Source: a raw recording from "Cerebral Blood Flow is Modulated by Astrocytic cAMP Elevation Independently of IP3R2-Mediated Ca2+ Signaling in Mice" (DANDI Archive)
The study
The authors express bPAC, a bacterial enzyme that makes cAMP under blue light, in mouse cortical astrocytes by AAV. They ask whether raising astrocyte cAMP changes vessel diameter, and whether that needs calcium release through IP3R2. Comparisons include control mice, IP3R2 knockouts, startle and whisker stimulation.

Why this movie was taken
It is one of many recordings of vessels around a light pulse, not chosen for what it shows. A 12-week female bPAC mouse under ketamine-xylazine is filmed from above over somatosensory cortex with a one-photon macroscope. The file's strain field names an Itpr2 line; the caption does not give this animal's IP3R2 status. Albumin-mScarlet labels plasma, so surface vessels are bright. Left: fluorescence. Right: smoothed change from the first 18 s, black -5% to white +5%, mid-grey none; bright lines along both walls mean widening, dark lines narrowing, one of each movement. Blue light: 18.9-19.9 s; its camera leak can dim all vessels. Clip: 0-119.2 s, 150 frames, about 0.8 s apart, each averaging 4 raw frames, cut from a longer recording. Sideways shifts were corrected and broad brightness changes divided out. Scale not recorded.

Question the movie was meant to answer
Does the diameter of surface vessels change after the blue-light pulse, and if so where, when and in which direction?

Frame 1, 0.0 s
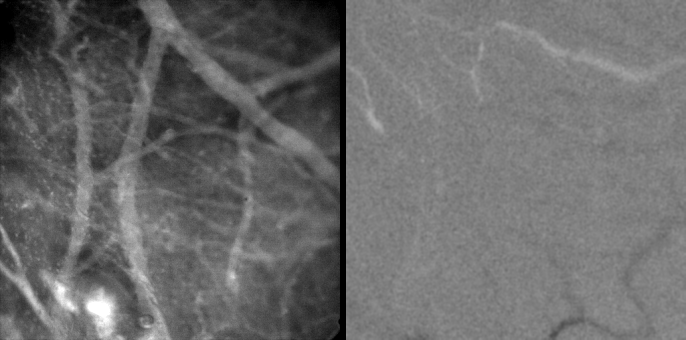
The system is the blood supply of the mouse somatosensory cortex. Arteries on the surface feed penetrating arterioles, and veins drain the tissue. Smooth muscle sets arterial diameter, and astrocyte endfeet wrap vessels within the cortex, where their signals can probably reach that muscle. In other work, astrocytes have been linked to both dilation and constriction through potassium, prostanoids and other messengers, with the direction depending on conditions. Here blue light will switch on bPAC and raise astrocyte cAMP, to ask whether vessel diameter follows and whether that needs calcium release through IP3R2, whose status in this animal is not given.

The light is still 19 s away, yet the bed is not perfectly still. Albumin-mScarlet fills the wide trunks. The middle and large trunks, which join, are probably veins; the leftmost trunk gives off a narrower branch that arches across the middle one, so it may be an artery. All roughly match their pre-light average. Fainter, slender vessels of uncertain type differ from it: a long one passing near the large trunk and a short one on the far side of the field are brighter, while curved vessels in the opposite corner are darker. This could be spontaneous vasomotion or a change in how much plasma they hold; the single lines do not show which. Any response to light must exceed these fluctuations.

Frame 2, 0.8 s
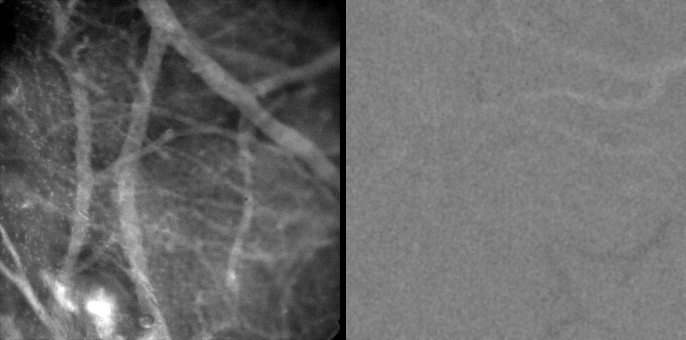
Smooth muscle has probably not changed vessel tone in any sustained way over this interval. The slender vessels that stood out above their pre-light average, the long one beside the large trunk and the short one across the field, have fallen back to near baseline within 0.8 s, and the darker curved vessels in the opposite corner have mostly faded too. Only weak, single lines remain, some along different courses from before, while the wide presumed veins still match their average.

This weakens my earlier suggestion of spontaneous vasomotion, which in other cortical recordings cycles over roughly ten seconds. Faster causes fit better: residual pulse or breathing pulsation that averaging did not fully remove, or slight movement of the brain surface. The frames cannot separate these. With bPAC not yet activated, brief departures like these set the background: a light response should persist over several frames and show on both walls.

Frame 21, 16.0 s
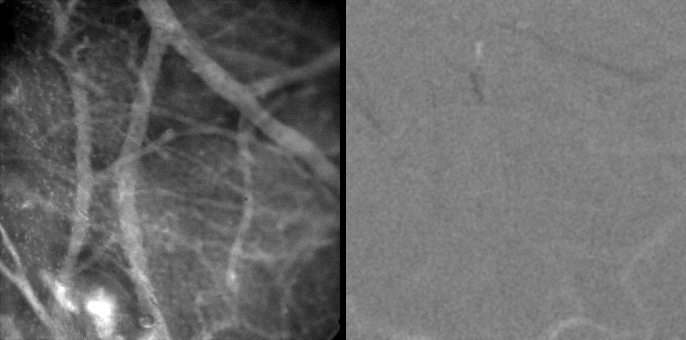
The bed is still in its resting state, with bPAC not yet activated, and no vessel shows sustained widening or narrowing; the leftmost trunk's width wanders by only about 1%. The slender vessels, in contrast, keep swinging between brighter and darker every few seconds. The curved ones in the opposite corner are bright around 6-10 s, dark at 11-15 s and bright again at 16.0 s, while the segment beside the middle trunk and the far-left line mostly do the opposite. The slender vessel alongside the large trunk has been darker since 14.4 s. At the same moment the arching vessel and an oblique branch brighten faintly, then weaken, so the arterial tree itself has small spontaneous fluctuations.

The swings are single lines with no paired walls, so they need not be diameter changes, and my first note was too quick to read brightness as a possible sign of vasomotion. Red cells exclude albumin-mScarlet, so shifts in the mix of cells and plasma could brighten or darken a vessel at constant width. The short segment fits this best: its upper and lower parts take opposite signs at 16.0 s, probably as cell-rich and plasma-rich stretches pass.

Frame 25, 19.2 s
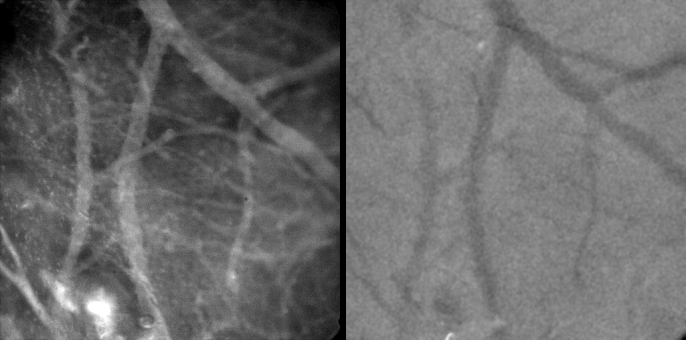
Blue light is now reaching the cortex, so bPAC in the astrocytes should be starting to make cAMP, but the vessels show no readable diameter response yet. The presumed veins and many thinner vessels darken together, between 18.4 and 19.2 s, across their whole width instead of along paired walls. That pattern fits blue light leaking into the camera and diluting vessel contrast, not constriction. It is also probably too fast and uniform for cAMP to build up, alter astrocyte signalling and reach smooth muscle. A small diameter change could be hidden until the light ends.

The slender vessel beside the large trunk was already darker than average from 16.0 to 18.4 s, so persistence over several frames, my earlier criterion, is not enough without paired walls. The curved vessels' brightening had faded by 18.4 s. The short segment by the middle trunk kept changing, its upper part darkening then turning bright again, which still fits passing plasma and red cells.

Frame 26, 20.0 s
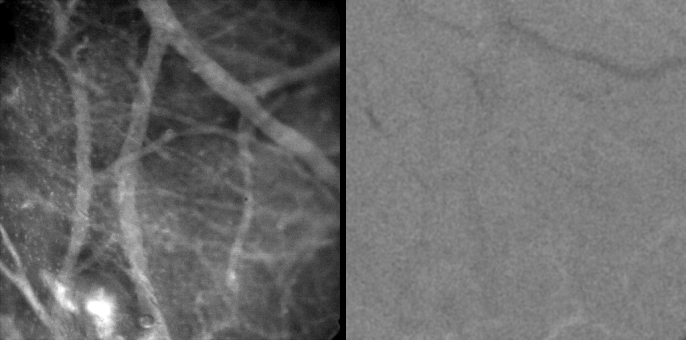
The blue light has just ended, and the vessels show no diameter response yet. The wide trunks darkened with the light and are back at their pre-light average within 0.8 s, with neither wall marked. Recovery that abrupt supports the camera-leak reading; a real constriction would need smooth muscle to relax and the vessel to refill, probably over seconds.

The astrocytes may still be raising cAMP. In neurons, currents driven by bPAC-made cAMP peaked about 1 s after a flash began and fell by half over about 10 s (PMC8522238), and any signal to smooth muscle would still have to develop. The slender vessel beside the large trunk remains darker than average, as a single line. It was already dark from 14.4 s, so the light did not start this, and a larger share of red cells or a small tone change could explain it. Short dark stretches near the middle trunk and farther across the field, and faint brightening of the curved vessels in the opposite corner, resemble the earlier background.

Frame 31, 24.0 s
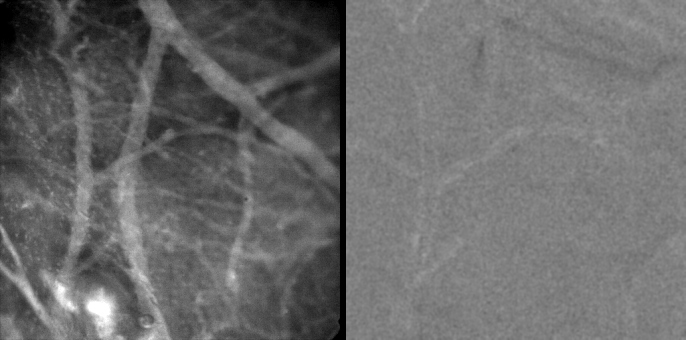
The arterial tree is now widening, about four seconds after the light came on. At 22.4 s the leftmost trunk and its arching branch are still at resting width; by 23.2-24.0 s both edges of the trunk brighten together, clearest at its lower end, and the arch and the oblique branch near that end brighten with them. The trunk is about 2% wider than before the light and the arch about 4-6%, against a resting scatter near 1%. Two bright edges on one vessel mean widening, not sideways movement, so smooth muscle is probably relaxing along connected branches. I was therefore probably right to doubt that the leftmost trunk is a vein; it behaves as an artery, while the middle and large trunks show no such step.

The delay leaves time for astrocyte cAMP to act on smooth muscle, directly or through calcium, but the frames show neither step, and the light itself or spontaneous vasomotion could also do this.

Elsewhere the background continues: the slender vessel beside the large trunk stays dark, the segment by the middle trunk flips sign again, and the curved vessels darken briefly at 20.8-21.6 s and recover.

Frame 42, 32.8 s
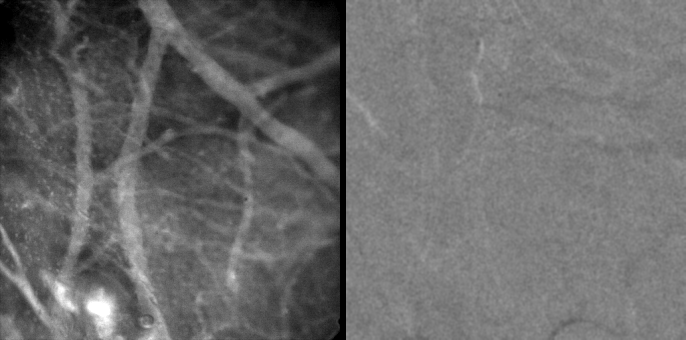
The leftmost trunk and its arching branch widened and have now returned almost to resting width. Bright lines run along both edges of the trunk, and along the arch and the oblique branch, through about 24-30 s. The trunk is about 3% wider at its peak, around 26-29 s, and the arch about 5%, touching 6% at 27.2 s. The arch narrows again from 28.0 s, the trunk a little later, and by 32.8 s both are within about 1% of rest. Paired walls over ten or so frames make this a real dilation, confirming that the trunk is more likely an artery than a vein: its smooth muscle relaxed and then regained tone. The middle trunk brightens only slightly and across its whole width, so it shows no clear widening, as a passive vein might not.

The timing suits astrocyte cAMP acting on the muscle, and the change is larger and longer than anything before the light. Spontaneous vasomotion or an effect of light alone cannot be excluded in a single trial, and IP3R2's role cannot be judged.

The segment by the middle trunk and a distant far-left line brighten together at 27.2 and 32.8 s, as single bands, while the trunks keep their place. Shared shifts in plasma and red-cell content still fit this better than brain movement.

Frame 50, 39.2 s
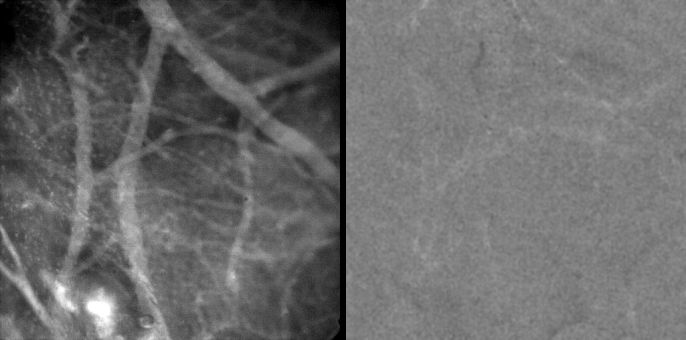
The artery network shows no sustained dilation over this interval. Its smooth muscle is probably near resting tone: the leftmost trunk and the arch average less than 1% above their pre-light width, so the earlier widening has ended. The arching vessel brightens faintly at 35.2 s, loses that signal by 36.8-37.6 s, when the trunk is if anything slightly narrow, and brightens again at 39.2 s. Swings of 1-2% lasting a frame or two are the size of the resting scatter and do not resemble the ten-frame dilation at 23-32 s.

The segment by the middle trunk and the distant far-left line brighten together at 33.6, 36.8 and 38.4 s, while the curved vessels darken. Each changes as a single band, so the share of plasma in these linked vessels is probably shifting, perhaps paced by breathing or pulse, rather than muscle tone. The large trunk's line at 39.2 s follows mainly one edge, so it does not show widening.

Faint paired edges at the leftmost trunk's lower end at 39.2 s could mark renewed widening, but only if they persist.

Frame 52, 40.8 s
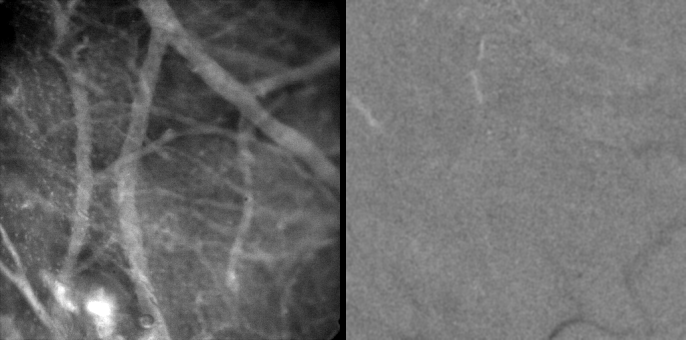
The arteries have not dilated again; their smooth muscle is probably still near resting tone, about 21 s after the light. The faint paired edges at the leftmost trunk's lower end, which I said could mark renewed widening, are largely gone by 40.0 s, as is the arching vessel's brightening. Smooth muscle would be unlikely to relax and regain tone within 0.8 s, so neither was probably a diameter change.

At 40.8 s the segment by the middle trunk and the far-left line brighten together again while the arch is unmarked. The curved vessels in the opposite corner darken as single lines, much as they did at 0.0 s while the far-left line was bright. Since this combination existed before bPAC was activated, and fills each vessel without marking two walls, it is probably a shared shift in plasma and red-cell content, not late constriction driven by astrocyte cAMP. The wide presumed veins show no paired-wall change.

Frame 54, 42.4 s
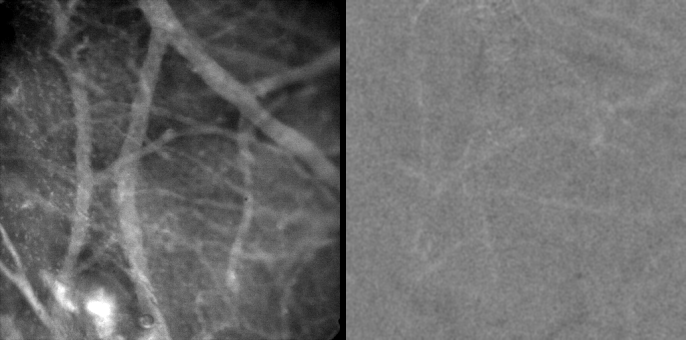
The artery network may be dilating again, more weakly. After an almost unmarked bed at 41.6 s, the arching vessel is about 4% wider at 42.4 s and the leftmost trunk about 1-2%, and the oblique branch near the trunk's lower end brightens with them. This is the same connected set that widened after the light. A thin vessel crossing the cortex and the branch meeting the large trunk also join in.

That shared course suits smooth muscle relaxing along one arterial tree, either as spontaneous vasomotion or as a late effect of astrocyte cAMP. So far it is a single frame, and the trunk's change is close to its resting scatter, so real widening should persist and strengthen. The segment by the middle trunk has turned slightly dark, as it often does independently of the arch.

The curved vessels' darkening is weakening by 42.4 s, which further weakens any case for late constriction there.

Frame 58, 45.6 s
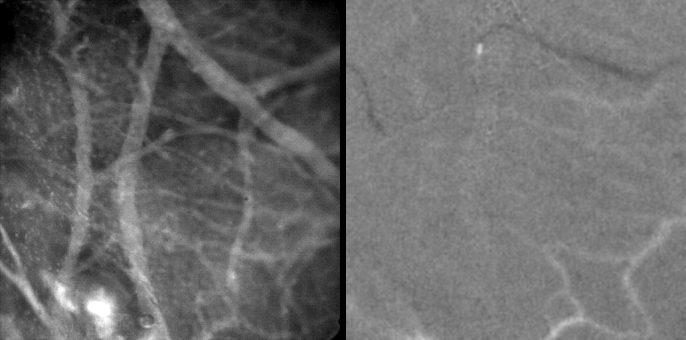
The arterial tree completes a second, shorter widening. From 42.4 to 44.0 s both edges of the leftmost trunk and the arch are bright again, with the trunk about 2% and the arch about 4% wider on average, and by 44.8 s both are close to rest. It is smaller and lasts about 2 s, against roughly 9 s for the dilation after the light. A vessel tree that does this on its own about 23 s after a pulse is probably showing spontaneous vasomotion, although a late cAMP effect cannot be excluded.

The curved vessels in the corner opposite the leftmost trunk then give the brightest signal since the light. They are quiet at 44.0 s, brighten at 44.8 s and more strongly at 45.6 s, together along several connected branches. The brightening fills each vessel rather than marking two walls, so more plasma at constant width fits at least as well as widening. Meanwhile, the slender vessel beside the large trunk and the short far-side vessel darken. That is the reverse of the 0.0 s pattern, so the opposing change predates bPAC activation and need not be a response to it.

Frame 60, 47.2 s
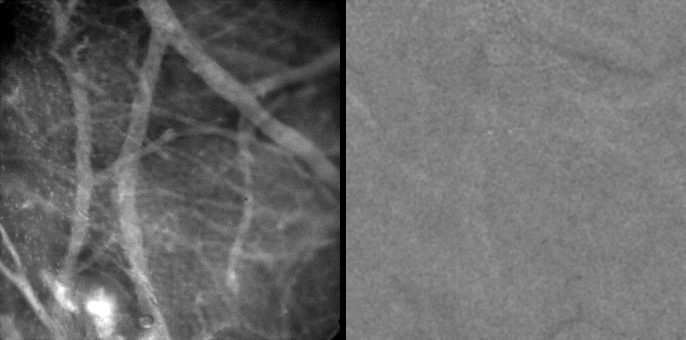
The curved vessels did not sustain a dilation, and the arteries are probably near resting tone about 27 s after the light. The curved vessels' brightening weakens at 46.4 s and is gone by 47.2 s, so the whole episode, which began at 44.8 s, lasted only about 2 s and never marked paired walls. The leftmost trunk and the arch stay near their pre-light width throughout.

The fading is not quite uniform: a branch joining two of the curved vessels is clearer at 46.4 s while its neighbours are already dimming. The darkening of the slender vessel beside the large trunk also weakens, and the short far-side vessel goes from dark to faintly bright. Such linked, opposite changes, each filling a vessel while the wide trunks keep their place, suggest that plasma and red cells are being redistributed among these vessels, perhaps with breathing or pulse. A small focus change cannot be ruled out, but a cAMP-driven change in muscle tone is unlikely.

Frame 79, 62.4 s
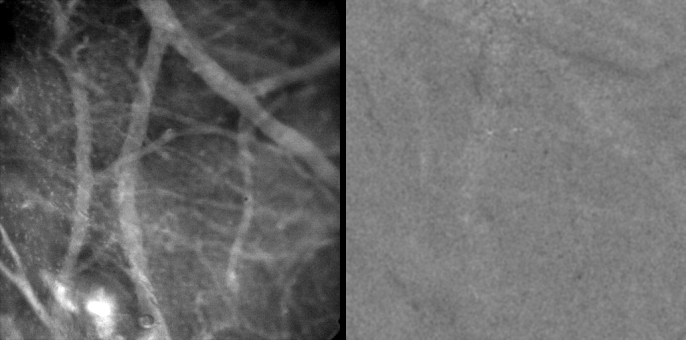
The surface arteries show no sustained widening or narrowing from 27 to 42 s after the light, so their smooth muscle is probably near resting tone. The leftmost trunk averages close to its pre-light width. The curved vessels brighten at 52.0, 57.6 and 60.0 s, when the far-left line is dark or near baseline, and darken at 54.4 s, when the line is faintly bright again.

A compact spot at the upper end of the segment beside the middle trunk is bright at 52.0 s, dark at 54.4 s, then strongly bright at 57.6 and 60.0 s while the stretch below is dark, and is gone by 62.4 s. Opposite signs a short way apart along one vessel, with no second wall marked, fit pockets of plasma and red cells better than movement, and the same explanation probably serves the linked vessels farther away.

The slender vessel beside the large trunk stays dark, but as a single line already present before bPAC activation. Faint brightening along the leftmost and middle trunks at 62.4 s is too weak to call dilation.

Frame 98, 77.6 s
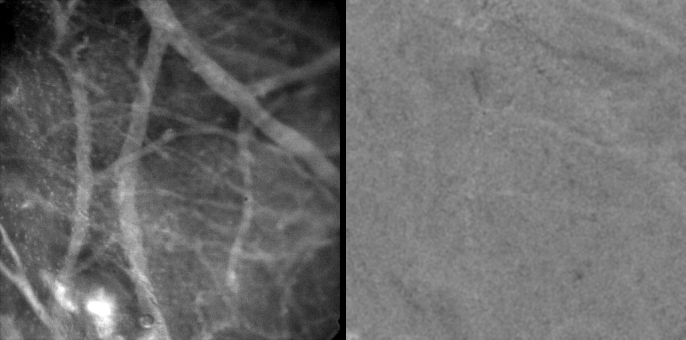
The surface arteries still show no sustained widening or narrowing, so their smooth muscle probably stays near resting tone from 43 to 58 s after the light; the leftmost trunk is at most about 1% narrower than before the light, no more than its resting scatter. The faint brightening of the leftmost and middle trunks fades. The curved vessels go from dark at 67.2 s to strongly bright at 72.8 s, then back to near baseline by 75.2 s, while the far-left line does the opposite, turning bright and then dark.

The compact spot by the middle trunk returns at 72.8 s, in the same combination as at 57.6 and 60.0 s: curved vessels bright, far-left line dark. Independent pockets of plasma would be unlikely to keep that timing, so something shared must redistribute cells and plasma among these vessels. Breathing or pulse pressure could do this, if the vessels belong to one connected network, but the frames do not show the link.

At 77.6 s a thin vessel running from the middle trunk toward the large one brightens faintly, but without paired walls this is not dilation.

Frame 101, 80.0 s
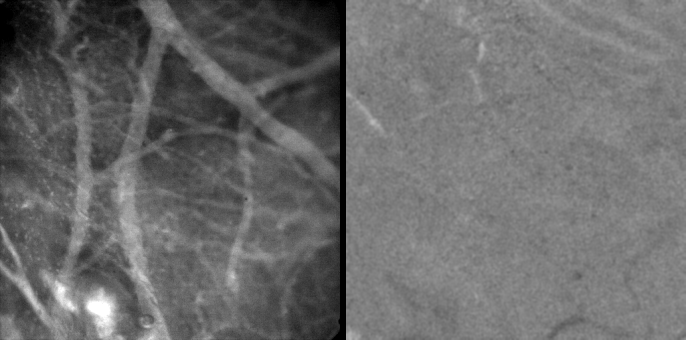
The surface arteries still show no sustained widening or narrowing about 60 s after the light, so their smooth muscle probably remains near resting tone. The thin vessel between the middle and large trunks loses its faint brightening by 78.4 s, too quickly for a lasting dilation, and the presumed veins show no paired-wall change.

The linked pattern has switched again: the segment by the middle trunk goes from dark at 77.6 s to bright at 79.2-80.0 s, the far-left line brightens with it, and parts of the curved vessels darken. Such distant vessels changing together, each along its whole width, still suggest shared shifts in plasma and red-cell content more than separate changes in muscle tone. The segment's upper spot and lower stretch are now bright together, so its parts do not always oppose each other.

Beyond the large trunk, two roughly parallel lines become clearer by 80.0 s. They may be neighbouring thin vessels or paired walls; no wider vessel is resolved between them, so dilation would need persistence.

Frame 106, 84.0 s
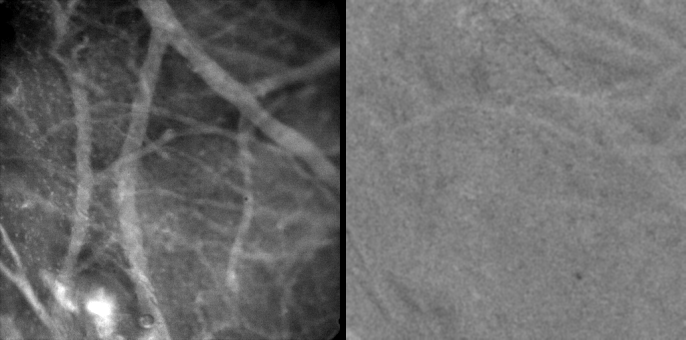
The arterial tree is not dilating again about 64 s after the light. At 84.0 s a thin vessel that crosses the leftmost and middle trunks above the arch brightens along much of its course, with the branch meeting the large trunk, but the arch itself is unmarked. The leftmost trunk is instead about 2% narrower than before the light, with both edges of its lower part slightly dark, which is too brief to separate from its ordinary fluctuation. The thin vessel's single line could be slightly more plasma or a small focus change.

The segment by the middle trunk and the far-left line stay bright through 82.4 s, with the curved vessels dark, then all move back toward baseline by 84.0 s and the lower segment turns dark. This is the same opposed pattern as before the light.

The lines beyond the large trunk persist for the whole 4 s, varying in strength, and more appear beside them by 84.0 s. They are therefore more likely neighbouring thin vessels than one vessel's walls; slightly more plasma, mild widening or a focus shift could brighten them. The presumed veins show no paired-wall change.

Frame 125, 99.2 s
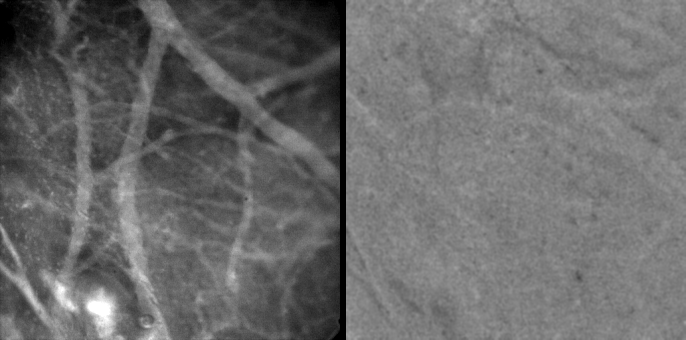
The leftmost trunk, the likely artery, may be slightly constricted late in this interval, 66-79 s after the light. It dips by about 2% around 84-85 s, recovers by 87-93 s, then stays about 2% narrower from 94.4 to 99.2 s, with both edges of its lower part faintly dark. The arch does not narrow with it. A change this small and this late is more likely spontaneous vasomotion or slow drift than a cAMP effect.

The slender vessel beside the large trunk, dark through nearly all of the time since 14.4 s and back near baseline only briefly around 80-82 s, is dark again by 88.8 s and stays so at 99.2 s. It is still a single line that predates bPAC activation, so narrowing is not shown. At 99.2 s one edge of the large trunk is dark and the other faintly bright, which means slight displacement.

The segment by the middle trunk is bright at 86.4-88.0 s. Afterwards diffuse darkening spreads beside the upper middle and leftmost trunks, clearest from 94.4 s; focus drift or changing tissue blood content probably explains it.

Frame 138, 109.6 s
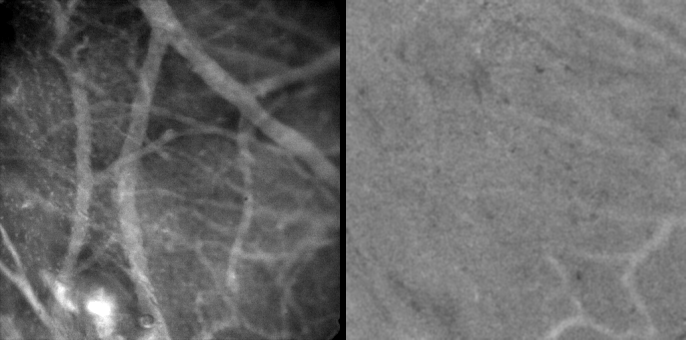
The leftmost trunk's slight narrowing eases to about 1% by 101-108 s, so no lasting constriction has developed 79-90 s after the light, and arterial smooth muscle is probably near resting tone. The arch is marked mainly along one edge, which points to slow displacement more than widening.

The curved vessels brighten at 102.4 s, fade by 104.0 s, return at 106.4 s, are dark at 108.0 s, then brighten strongly along several connected branches at 109.6 s. Arteriolar muscle would be unlikely to relax and regain tone that often within seconds. The signal fills each branch without marking two walls, so shifts in plasma and red-cell content, perhaps paced by breathing or pulse, fit best; a small focus change remains possible.

The slender vessel beside the large trunk lightens only for a moment at 108.0 s and is still dark at 109.6 s. It has been dark for most of the time since before the light, and as a single line it does not establish constriction. Diffuse darkening near the upper trunks persists, probably from slow focus drift or tissue blood content.

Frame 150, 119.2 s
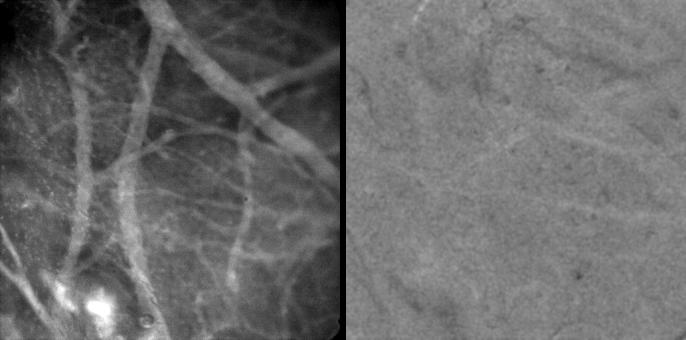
The surface arteries end the clip with no established constriction and no clear dilation, 90-99 s after the light. The leftmost trunk returns from about 2-3% narrow at 110.4 s to its pre-light width by 119.2 s. The arch measures about 2-3% wider from 114 s, but one edge is far brighter than the other, so slow displacement accounts for at least part of this. It does not repeat the paired-wall dilation of trunk and arch together that followed the light.

The curved vessels lose most of their brightening by 111.2 s, regain it by 114.4 s, weaken at 116.0 s, brighten again at 117.6 s and fade by 119.2 s. The compact spot by the middle trunk is bright with them at 114.4 and 117.6 s, so shared shifts in plasma and red-cell content still fit better than repeated relaxation.

The slender vessel beside the large trunk stays dark when the curved vessels fade. Slow constriction remains possible there, but it is a single line that has been dark since before bPAC was activated.

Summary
Arteries on the mouse cortical surface feed the tissue and veins drain it. Smooth muscle sets arterial diameter, and astrocyte endfeet within the cortex can signal to that muscle. Here blue light at 18.9-19.9 s should make bPAC raise astrocyte cAMP. Before the light the leftmost trunk, a likely artery, varied in width by about 1%, while slender vessels kept brightening and darkening.

At 19.2 s the vessels dimmed together, then recovered by 20.0 s, which fits camera leak and not constriction. From 23.2 s the leftmost trunk, its arching branch and an oblique branch widened, with both edges of the trunk bright. The trunk reached about 3% and the arch about 5-6% above rest at 26-29 s, and both were within about 1% of rest by 32.8 s.

A smaller widening of the same tree lasted from 42.4 to 44.0 s. The trunk was about 2% narrow at 94-100 s and back at rest by 119.2 s. The curved vessels flickered throughout, out of step with the far-left line. Shared shifts in plasma and red-cell content probably explain this flicker, since it fills each vessel and the trunks keep their place. The middle and large trunks, probably veins, showed no clear diameter step.

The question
Yes, in this trial: the leftmost trunk and its branches, probably arterial, widened briefly. Widening began about 4 s after the light came on, peaked at 26-29 s and was nearly over by 32.8 s. The two bright edges at 24.0-28.8 s rule out simple movement, and the change is larger and longer than any other in the clip. No lasting constriction followed. The cause is not shown. The weaker widening at 42.4-44.0 s shows that the tree also fluctuates later, and in a control mouse given the same pulse a small vessel brightened from about 23 s while a large trunk narrowed by about 1-2%. Spontaneous vasomotion or light itself (known to affect vessels without any opsin; cited in PMC9481242) therefore remains possible. One trial cannot assign the widening to cAMP, and IP3R2's role cannot be judged.

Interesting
1. The trunk, arch and oblique branch widened together after the light and again at 42.4-44.0 s. They are probably one arterial tree sharing tone, perhaps through endothelial gap junctions, which carry dilation over long distances in other work (PMC9481242). Confidence is moderate. Width profiles over repeated light and no-light trials, with an artery label, would test this.

2. The curved vessels often brightened when the far-left line and the segment by the middle trunk darkened, before the light as well as after. They may belong to one connected network in which plasma and red cells are redistributed, perhaps paced by breathing or pulse and made to look slow by 0.8 s sampling. I am confident the pattern is linked, less so of its cause. Faster imaging with labelled red cells and breathing and heartbeat recordings could test this.

3. Small bright spots fill the far-left tissue in every frame shown. They could be dural or perivascular macrophages that took up albumin-mScarlet, or merely label deposits; this is a guess. Two-photon depth imaging and CD206 staining would test it, and show whether the far-left line lies in dura.

